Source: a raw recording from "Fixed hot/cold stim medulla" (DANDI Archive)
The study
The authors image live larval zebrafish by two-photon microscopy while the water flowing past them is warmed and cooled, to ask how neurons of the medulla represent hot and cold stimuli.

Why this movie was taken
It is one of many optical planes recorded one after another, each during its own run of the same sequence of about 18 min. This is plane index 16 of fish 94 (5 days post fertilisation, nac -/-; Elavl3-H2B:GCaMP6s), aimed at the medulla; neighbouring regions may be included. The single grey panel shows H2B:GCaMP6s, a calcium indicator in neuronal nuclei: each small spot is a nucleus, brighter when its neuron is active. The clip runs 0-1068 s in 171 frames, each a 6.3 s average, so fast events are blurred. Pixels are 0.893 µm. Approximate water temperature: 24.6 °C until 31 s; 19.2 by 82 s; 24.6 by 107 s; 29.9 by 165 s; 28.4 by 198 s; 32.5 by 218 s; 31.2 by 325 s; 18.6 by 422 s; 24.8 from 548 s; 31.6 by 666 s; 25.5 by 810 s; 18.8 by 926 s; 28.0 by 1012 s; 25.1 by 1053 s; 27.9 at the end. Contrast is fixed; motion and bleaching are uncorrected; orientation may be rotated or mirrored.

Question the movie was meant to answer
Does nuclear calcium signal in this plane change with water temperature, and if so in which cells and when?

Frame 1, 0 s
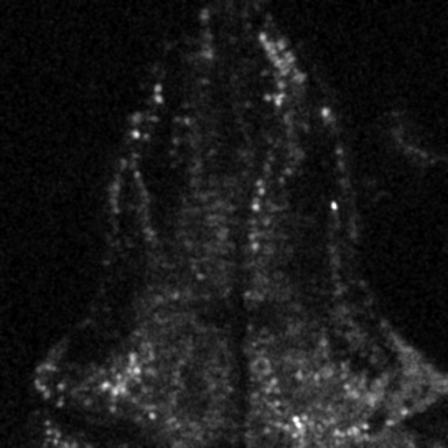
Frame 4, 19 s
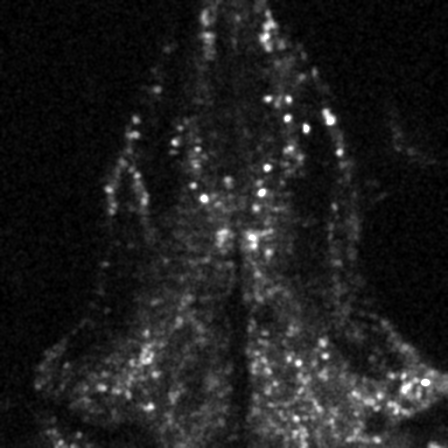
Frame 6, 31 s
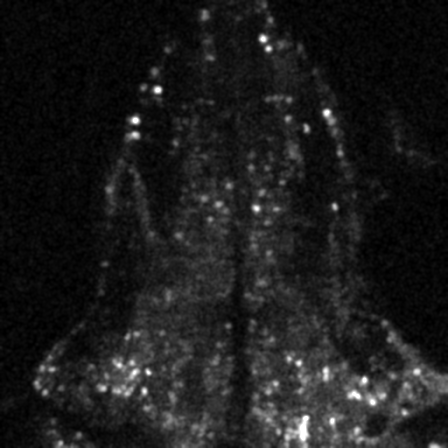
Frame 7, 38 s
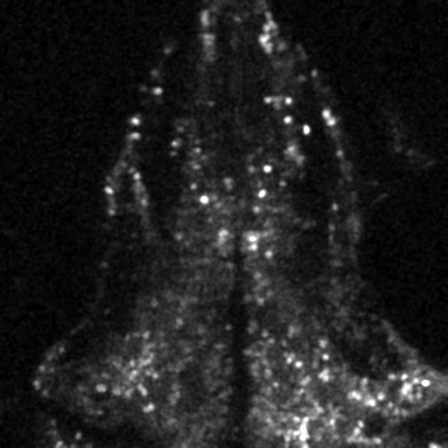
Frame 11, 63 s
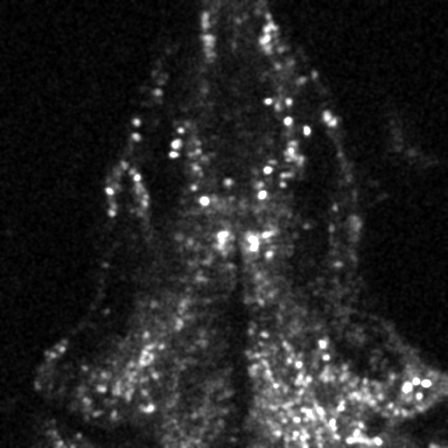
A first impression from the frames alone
The ensemble called cold-recruited is already active at constant 24.6 °C before the first cooling. Seen: the 19 s pattern (paired midline groups, medial-column files, forked chain, bright rostral side) closely matches 38-63 s during cooling and also resembles 396 s. It is absent at 0 s and mostly lost at 31 s. So cold is not required to light this set. Inference: it may be a general arousal or motor-related ensemble that cooling also engages, or a response to scan onset. The sequence ends at 27.9 °C and starts again at 24.6 °C, so cooling between successive runs could also have driven it. A depth excursion to the plane seen in cooling is a strong rival.

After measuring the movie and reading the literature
Half the cold-responsive cells fired once before cooling
In one recording of a larval zebrafish hindbrain, about half of the cell sites that later brightened during cooling (127 of 264) also brightened together for roughly 20 seconds while the logged water temperature was still steady; the cause is unknown, and five other recordings showed no event of that size.

What could not be tested comes first: there is no tail record, raw temperature trace, scan-only control or depth stack, so the cause of this event is unknown.

What is seen is clear. Of 264 sites recruited by the second cooling, 127 brighten at 19 s and 9 dim; of 123 other sites, 5 brighten and 15 dim. A quiet control gives none. Signal in the set goes from 0.45 at 0 s to 1.81 at 19 s and 0.69 at 31 s, then to 3.56 in the first cooling. The pattern across sites resembles early cooling (rank correlation 0.80 with no shared frames) and the second cooling (0.61), and hardly warmth (0.15). It does not resemble the third cooling well (0.26), which is also weaker, 1.05, than this event. So about half the set was active at a steady logged 24.6 °C, more strongly than during one later exposure to 18.4 °C.

The hardest rival was a change of depth. Against it, nuclei drift smoothly through the first six frames and step only when cooling begins; nuclei bright at 19 s were mostly already detectable in place, 77-90% against 23-24% by chance, and in the medulla 72 sites rise and 4 fall; few medulla nuclei vanish; a lateral landmark is steady. For it, a stricter texture test shows a round trip, likeness to plane 18 dips, registered centroids move about 0.3 px and back, sharpness changes, and 20 of 24 falling sites are rostral. I put real activity at about 80%, with some local movement possible rostrally.

The event is single. None of five other movies has one of this size; plane 18 of the same fish has a small early rise, about a fifth as large, and fish 95 a marginal one. All six movies do start with the cold set raised above the later plateaus, more than other sites. Runs end near 28 °C and restart near 24.7 °C, so cooling between runs may explain the raised start; that was not measured, and it does not readily explain a peak that comes and goes within 30 s.

A spontaneous movement or arousal episode is my preferred cause, at about 50%. It fits work on temperature-stimulated larvae in which behaviour-driven neurons are enriched in hindbrain (PMC10310322) and an ensemble shared by spontaneous and evoked turns (PMC10942351). What is new is one episode in one plane. Averaging blurs its onset but cannot have made it. The practical point is that, in this run, the first 31 s is not a quiet baseline, and that cold responses should be checked against movement before being read as temperature coding.

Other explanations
1. Unlogged temperature change at the fish (about 0.2). For: runs end near 28 °C and restart near 24.7 °C; the cold set starts raised in 6 of 6 movies (0.59-1.07, against 0.05-0.34 in the 24.8 °C plateau after the first cooling) while other sites start at -0.06 to 0.39, so uniform bleaching is not enough. Against, for the peak itself: it comes at 19 s, reverses by 31 s, no event of its size occurs in 5 other runs, and the y-step seen with cooling at frame 7 is absent at frame 4. Inter-run cooling was not measured.
2. Depth or tilt excursion (about 0.12). For: the counter-evidence listed above. Against: smooth raw centroids, nuclei present in place before and after, lopsided medulla change, steady lateral marker. Temperature-linked movement up to 4 px in y is real, so part of the cold/neutral contrast that defines the set may itself be depth.
3. Scan-onset response (about 0.08). For: a small early rise in plane 18 and a marginal one in fish 95. Against: peak delayed to 19 s; all 5 others share the onset without an event of this size.
4. Noise or display ceiling (below 0.02): quiet control 0 and 0; about 3% of 74 top sites near ceiling at frame 4.

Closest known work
Nearest, PMC10310322 (MINE; opened in passages). Same: larval zebrafish, H2B:GCaMP6s, two-photon, temperature stimuli; behaviour-driven neurons enriched in hindbrain, swim-start neurons in medial hindbrain. Differs: laser heat, tail recorded; no pre-stimulus event in the passages read. Left as new: one pre-cooling episode in 127 of 264 cold-recruited sites of one plane.
PMC10942351 (opened in passages). Same: an ensemble shared by spontaneous and stimulus-evoked turns. Differs: visual stimuli, behaviour recorded.
PMC6134141 (opened in passages). Same: medial hindbrain stripe locked to swimming. Differs: no temperature; likeness to our columns is resemblance only.
PMC8996001 (opened in passages). Same: hindbrain imaging during cooling, with surges suggested as a possibility. Differs: anaesthetic cooling to 11 °C.
PMC4841782 (not opened; abstract): locomotor hindbrain populations.

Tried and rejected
Corrected from the first version: (1) nuclei already visible at the frame-4 positions are 77/90/85% in frames 1/2/6 (I had misread the frame labels), now with a null. (2) The 0.89 correlation shared frame 6; the unshared value is 0.80. (3) '75 up, 0 down' used a fixed threshold on cold sites; the sd test on all medulla sites gives 72 up, 4 down. (4) '71 of 74 top risers are cold' dropped, base rate 73%; replaced by 127/264 against 5/123. (5) 'No rise elsewhere' narrowed for plane 18.
Undecided depth gauges: dark-band ratio and midline slit, noisy or affected by neighbours. A looser texture mask showed no clear round trip, the stricter one a mild one; both kept. Site-level linear correlations are lower: (f4-f6) 0.55/0.52/0.53 and (f4-f1) 0.72/0.45/0.65 with cool 1/cool 2/sustained cold.
Averaging: 15 raw frames per frame, smoothing, resizing and gamma cannot create a rise in selected sites that spans four averaged frames, but they blur the onset and could hide single bouts or brief movement; an averaged frame can mix depths. Contrast is fixed, so display scaling is not the cause.

